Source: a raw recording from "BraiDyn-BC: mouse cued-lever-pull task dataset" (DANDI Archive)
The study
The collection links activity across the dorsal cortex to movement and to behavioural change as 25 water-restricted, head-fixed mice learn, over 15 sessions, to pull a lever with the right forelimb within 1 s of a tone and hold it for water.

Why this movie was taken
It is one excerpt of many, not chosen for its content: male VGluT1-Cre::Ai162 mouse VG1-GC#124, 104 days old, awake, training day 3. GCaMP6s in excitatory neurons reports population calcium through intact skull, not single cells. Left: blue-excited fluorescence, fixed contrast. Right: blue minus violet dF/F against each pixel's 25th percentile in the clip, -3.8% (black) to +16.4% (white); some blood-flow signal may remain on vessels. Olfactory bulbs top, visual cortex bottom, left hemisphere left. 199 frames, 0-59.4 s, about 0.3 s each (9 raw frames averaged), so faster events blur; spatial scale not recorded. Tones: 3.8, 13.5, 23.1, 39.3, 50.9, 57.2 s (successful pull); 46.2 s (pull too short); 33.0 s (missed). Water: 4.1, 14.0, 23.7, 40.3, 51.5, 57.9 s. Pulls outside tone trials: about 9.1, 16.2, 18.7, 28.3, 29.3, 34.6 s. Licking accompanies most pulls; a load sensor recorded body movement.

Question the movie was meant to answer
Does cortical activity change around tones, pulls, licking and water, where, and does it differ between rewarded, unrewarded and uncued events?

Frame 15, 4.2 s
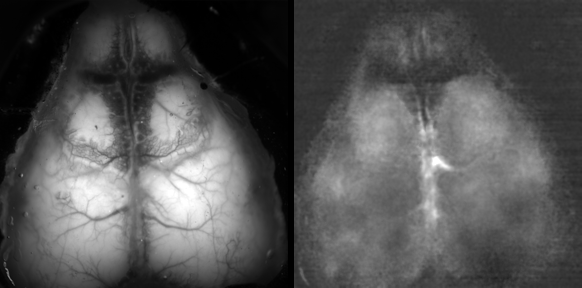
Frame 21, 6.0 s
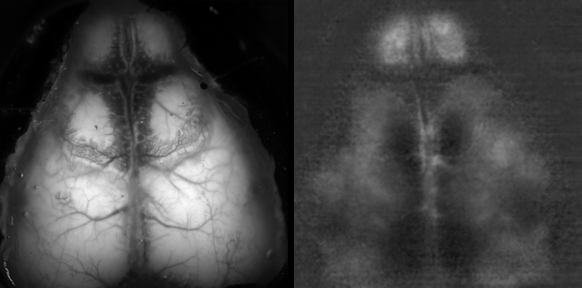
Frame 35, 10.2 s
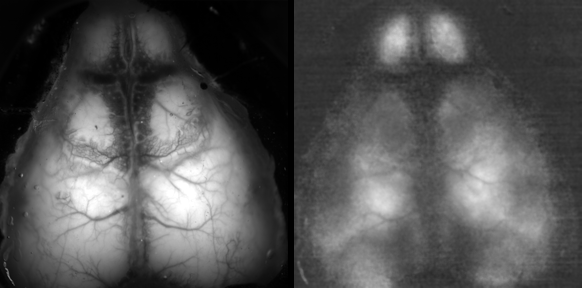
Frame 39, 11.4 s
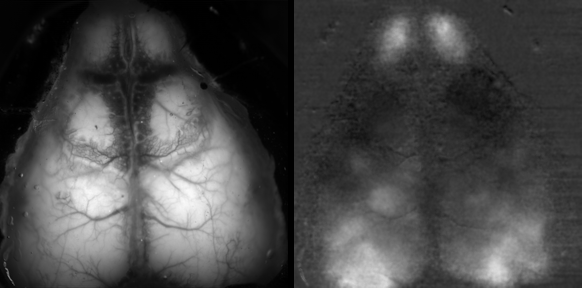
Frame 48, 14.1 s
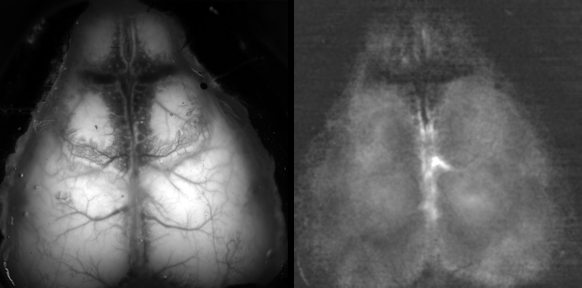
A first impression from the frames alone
Flare in the sinus at movement-bout onset may be venous filling turned positive by the channel subtraction. Frames: the sinus and one right-sided vein become brighter than cortex at several lick or pull onsets (4.2, 14.1, 34.8, 46.5, 57.6 s), with cued and uncued pulls, then fade as focal cortical patches grow. The vein branches are visible at 34.8 s. Other pulls lack it (9.9, 16.8 s). Established: haemoglobin absorbs violet more strongly than blue, so extra blood can lower violet more than blue. Inference: effort or breath-holding could fill the veins, and blue minus violet would then report a false rise. The same over-correction in tissue could supply part of the diffuse early rise, the movie's main apparent movement-onset response. The flare could also serve as a marker of bodily effort.

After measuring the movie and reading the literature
Midline brain veins flash when mice start moving
When mice start licking or moving, the large veins over the brain brighten for up to about a second in both imaging colours, most likely because they hold less blood and not more, and the two-colour correction leaves some of this behind as false activity.

The flare is real; the proposed venous filling has the wrong sign. The needed raw violet frames, vessel diameters, pressure and GFP-only mice were not available, so what follows about emptying is inference from a reconstructed violet signal.

In the main movie the sinus and a right-hand vein brighten at 11 of 11 lick-bout onsets, including 9.1 s, which the first reader thought lacked it. Undoing the display gives blue +18.9% and inferred violet +7.2% in the vein, +12.0% and +3.8% in the sinus. Blood absorbs both colours (established), so a filling vein should lose violet. Instead violet rises along the venous tree. Across six clips and four mice, dark vessels gain violet relative to surround at 56 of 59 onsets, with shift-test p of 0.005 to 0.036. Equally dim tissue without vessels changes little in most clips (for example 0.18 against 1.90%), so the display's damping of dim pixels is unlikely to create it. Image shift and uniform blur are too small.

One test went against my first reading. Blue brightening is not proof of emptying: in absolute counts vessels rise no more than surrounding cortex (406 against 407 in the main movie; less in the other five). Calcium light scattered over dim vessels can therefore make a large percentage rise and much of the corrected flare. Only the sinus and right vein exceed neighbours, by 451 to 341 and 849 to 788 counts, and the vein not at every onset. So the corrected flare is probably a mixture of unmasked light and scattered calcium.

The trigger is also looser than a lick. One mouse made no licks yet shows it at 7 of 8 pull onsets. Pulls without licking are mixed, and missed tones in two clips give small positive values. Load follows the vessel signal in five of six clips, but two-second bins cannot tell effort from simply moving.

The claim that it supplies much of the diffuse cortical rise is weak: 9% here, at most 22% elsewhere by fine-scale slope, with a crude upper figure near 40%.

Averaging nine raw frames blurs onset and hides order. One-to-one subtraction against a clip baseline, and damping, shape the corrected flare; the authors' regression would give another size. Excerpts were about one minute each and onsets were chosen by hand.

The nearest paper I opened, PMC11931294, already reports a fast haemoglobin fall in the same class of veins at running onset; PMC12119086 shows false fluorescence rises at locomotion onset. What remains new is seated lick and pull onsets and a remainder in violet-corrected calcium imaging. Neither cause nor use as an effort marker was tested. Masking midline veins is prudent.

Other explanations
Venous filling, violet falling (first reader): about 4%. Inferred violet rises in vessels at 53 of 59 onsets.
Scattered tissue calcium light over dim vessels: cannot give the violet rise by itself, but probably contributes much of the blue and corrected excess (absolute counts). As sole cause about 10%, needing violet inference to be wrong or calcium to leak into violet.
Motion or axial displacement: about 6%. Shift and uniform blur are too small in the main movie; shift reaches 0.2 px in other5, local dura movement is untested.
Oxygenation change without volume change: about 5%, untested.
Tissue false rise: fine-scale slope predicts 9% of the tissue onset rise in main, 22% in other6, 2% or less in four movies, with loose slopes (r -0.11 to 0.50). A cruder vein ratio gives about 40% in motor cortex, likely an overestimate because it includes calcium. So 'part' is possible, 'most' is not supported.

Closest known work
Nearest, opened: PMC11931294. Haemoglobin falls early in large veins draining to the sagittal sinus (mean minimum -2.77%) and meningeal veins (-3.97%) at locomotion onset in awake head-fixed mice. Same: vessels, inferred sign, movement trigger. Different: running; thinned skull over barrel cortex; direct haemoglobin measurement; dip not scaled by movement size, whereas here vessel signal follows 2 s load in 5 of 6 clips (which mixes moving with effort).
PMC12119086, opened: GFP-only mice show about 1% apparent rise at locomotion onset linked to vessel narrowing. Different: mainly two-photon.
PMC4181491, not opened (opening seen): dural vessels constrict in locomotion. PMC6893036, not opened.
Left as new: lick and lever-pull onsets as the trigger, and its appearance as a remainder in violet-corrected through-skull GCaMP imaging.

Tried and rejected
Filling (wrong sign in violet). Shift and blur. Damping (brightness-matched control; olfactory bulb). My earlier argument that blue brightening alone proves emptying: withdrawn, absolute counts do not support it. My earlier use of a dark skull speck as focus control is weak (very dim). 'Missed tones give no flare': holds for 1 of 1 in main (33.0 s) but not generally: other6 4 of 4 are positive (0.67-0.97; licks follow each within about 0.6 s) and other3 7 of 7 weakly positive (0.10-0.72, no licks; vessel violet itself up in only 3 of 7), so a small tone or arousal part is not excluded. Pulls without lick are mixed: main 0 of 1, other4 1 of 5, other6 1 of 2, other5 2 of 3 (third about 0), other2 0 of 1, other3 7 of 9. So neither lick nor pull alone is the proven trigger. Seven literature searches found nothing nearer.

